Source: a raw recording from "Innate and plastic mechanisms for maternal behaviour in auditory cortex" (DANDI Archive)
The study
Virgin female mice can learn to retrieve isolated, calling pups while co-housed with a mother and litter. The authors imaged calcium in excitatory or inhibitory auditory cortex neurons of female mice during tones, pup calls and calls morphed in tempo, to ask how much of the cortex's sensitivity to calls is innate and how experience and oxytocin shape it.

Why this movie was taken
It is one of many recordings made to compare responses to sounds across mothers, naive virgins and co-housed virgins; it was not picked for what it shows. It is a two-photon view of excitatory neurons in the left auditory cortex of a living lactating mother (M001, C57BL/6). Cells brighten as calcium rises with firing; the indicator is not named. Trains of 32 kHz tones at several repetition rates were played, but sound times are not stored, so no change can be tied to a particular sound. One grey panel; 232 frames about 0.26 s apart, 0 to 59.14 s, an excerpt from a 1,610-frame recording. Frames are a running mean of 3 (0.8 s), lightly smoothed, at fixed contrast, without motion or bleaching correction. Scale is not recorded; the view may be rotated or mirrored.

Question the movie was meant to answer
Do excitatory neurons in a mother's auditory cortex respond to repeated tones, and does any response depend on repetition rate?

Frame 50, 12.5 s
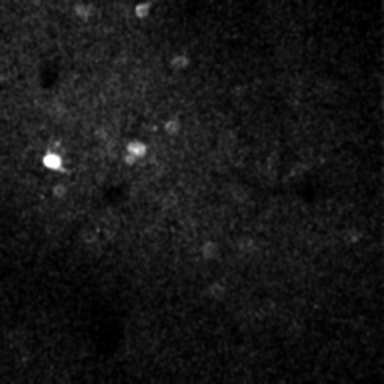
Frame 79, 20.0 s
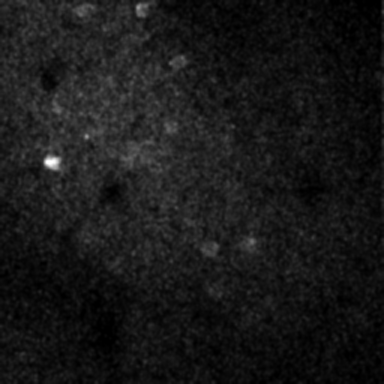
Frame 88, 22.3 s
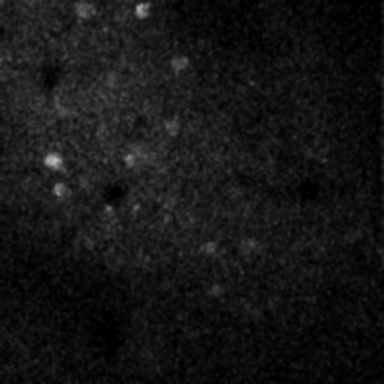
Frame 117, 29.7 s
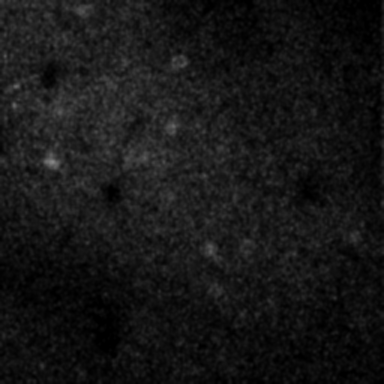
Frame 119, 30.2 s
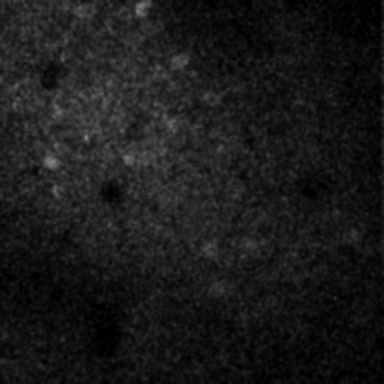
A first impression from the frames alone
The brightest neuron may be suppressed by the shared input and released afterwards. The frames show this soma still strong at 20.0 to 20.2 s and much dimmer by 21.8 s, a steeper-looking fall than over the preceding seconds, just as the mesh and other cells rise. It recovers slightly near 22.7 s. It also dims through the events near 40 and 51 s and is near its low at 30 to 32 s. Later rises follow some events (32.5 s and 55.3 s onward) but not the one at 40 s. None of the noted bursts of the large pair clearly starts in the first two seconds of a shared event. The notes treat the cell as simply not responding. In auditory cortex, sound can recruit inhibition that lowers firing in some excitatory cells; a cell with high tonic firing is the kind in which this would appear as a calcium drop. That this is inhibition is inference. Free decay after an earlier burst is the plain alternative.

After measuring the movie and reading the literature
Brightest neuron's dimming mostly looks like ordinary decay
A very active brain cell in a mother mouse clearly dimmed faster as its neighbours lit up in one of five regular events, but the dimming was no faster than its ordinary fading and did not reliably repeat, so silencing by the shared input is at most a weak hint.

Is the brightest neuron silenced when the surrounding tissue lights up, or simply running down after its own burst? The decisive tests cannot be run: sound times, unclipped raw frames and inhibitory cells are not available. Of the tests that could be run, slope change and burst timing came out against the reading; one firing estimate came out weakly for it.

The shared events are real, about every 40 frames. A sound every 40 raw frames would explain them, but that is inference.

The fall near 20 s is real. Core tau goes from ~8 s to ~1.9 s as the mesh rises. But up to 42% of the core was clipped in the seconds before, hiding earlier decline. In unclipped edge pixels, pre-event decay predicts 7 of 9 later frames within 11%, although the last five all lie below it; the two brightest unclipped groups steepen, the dimmer ones do not. The fall is no faster than calcium decays in this cell and its partner at other times (1.2-2.2 s).

Clear onset-aligned steepening occurs in 1 of 5 events. At 40 s the fall began 1.3 s early, though the core steepens again after onset; at 51 s the core eased while edge tau shortened; at 30 s the cell was at floor; at 9.5 s it was clipped. Mean slope change ranks mid-distribution (0.53).

For suppression: estimated firing is low in 4 of 4 later events, ranking 0.025 of 40 phases or 0.013 against circular shifts, and the paired neuron does not show it (0.40). Against: including the first, clipped event gives 0.14, other windows 0.10-0.30, a smaller region 0.075, and dropping the 20 s event 0.125. None of 30 screened cells reaches 0.05, and this cell was picked after being seen. I raise the probability slightly, to 17%.

Release is not supported: 6 burst starts are spread over the cycle (p = 0.58), and most, including that after the 30 s event, coincide with the unsuppressed partner's (r = 0.59), which suggests common drive.

Averaging could not make the 2 s fall; clipping exaggerates it; the excerpt limits the test to five events. Structure correlation argues against a focus jump.

Five other movies could not test this neuron. The source paper was unreadable. The nearest opened work already concerns call-evoked inhibition in mothers.

Seen: one faster fall. Untested: its cause. The claim extends to one cell only.

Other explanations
1. Event-locked suppression, possibly inhibitory: ~17%. For: the proxy results above; simulation gives rank <=0.025 in 58% of fully silenced and 3% of unsuppressed cells. Against: the rank is 0.10-0.15 with 4 frames and 0.18-0.30 with 12; 0.075 with a smaller region on the same cell, and 0 of 30 screened cells reach 0.05; dropping the 20 s event gives 0.125 and the 30 s event 0.075, though dropping either later event leaves 0.025. The cell was chosen after being seen; it was already at floor before the 30 s event.

2. Release or rebound: ~4%, within rival 1. For: 2 of 6 bursts start 2.0-2.5 s after onset. Against: the 31.9 s one, and those at 7.4, 15.0 and 46 s, are shared with the paired neuron, which is not suppressed; dS/dt correlates with dT/dt at r = 0.59, shift-null 97.5th percentile 0.25.

3. Data preparation. Clipping contributes, but not everything, since unclipped bright pixels bend. The 3-frame mean blurs onset by about +/-0.26 s and cannot create a 2 s fall. The 59 s excerpt leaves only 5 events. The single optical section cannot exclude axial shift.

4. Focus change: unlikely. Correlation of fixed structure with the mean image is steady at 0.59-0.66 through frames 70-92, though the soma centroid wanders 1-2 px.

5. Neuropil subtraction: unlikely; raw and subtracted traces rank similarly.

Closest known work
Nearest: PMC3403242 (opened in full). Single units in virgin and mother mouse auditory cortex; it cites earlier work on plasticity of call-evoked inhibition in mothers (Galindo-Leon 2009, PMC2709999, tried, not open). Same: mothers, sound, inhibition. Differs: spikes, known sound times, calls rather than tones. Nothing secure is left as new here: only an unproven single-cell example in calcium.
PMC9888713 (passages): inhibitory sidebands in mouse auditory cortex; notes inhibition is hard to see at low spontaneous rates. Differs: spikes, broadband sounds.
PMC7438056 (passages): callosal input inhibits most responsive regular-spiking cells. Differs: optogenetic, spikes.
PMC12685297 (passages): stimulating co-tuned cells lowers tone responses of other co-tuned cells. Differs: weaker responses, not silenced tonic firing.
PMC10499203 (passages): ongoing activity of auditory cortex cells correlates positively or negatively with locomotion, a possible non-sound cause.
PMC10372447 (one passage): nothing relevant found.

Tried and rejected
Edge trace at r > 0.9 gave no pixels; at r > 0.6 its 158 pixels fall before the 20 s event and flatten during it (-159 to -41), but include dendrites. The first clipping count used wrong rows, redone in a check. Phase-rank tests over time constants, windows and baselines were not robust; drop-one-event and 30-cell specificity tests were added. My earlier argument that the paired neuron is equally low at events was wrong and is withdrawn. Not possible here: aligning to sound times, unclipped raw data, imaging inhibitory cells, more than 5 events.

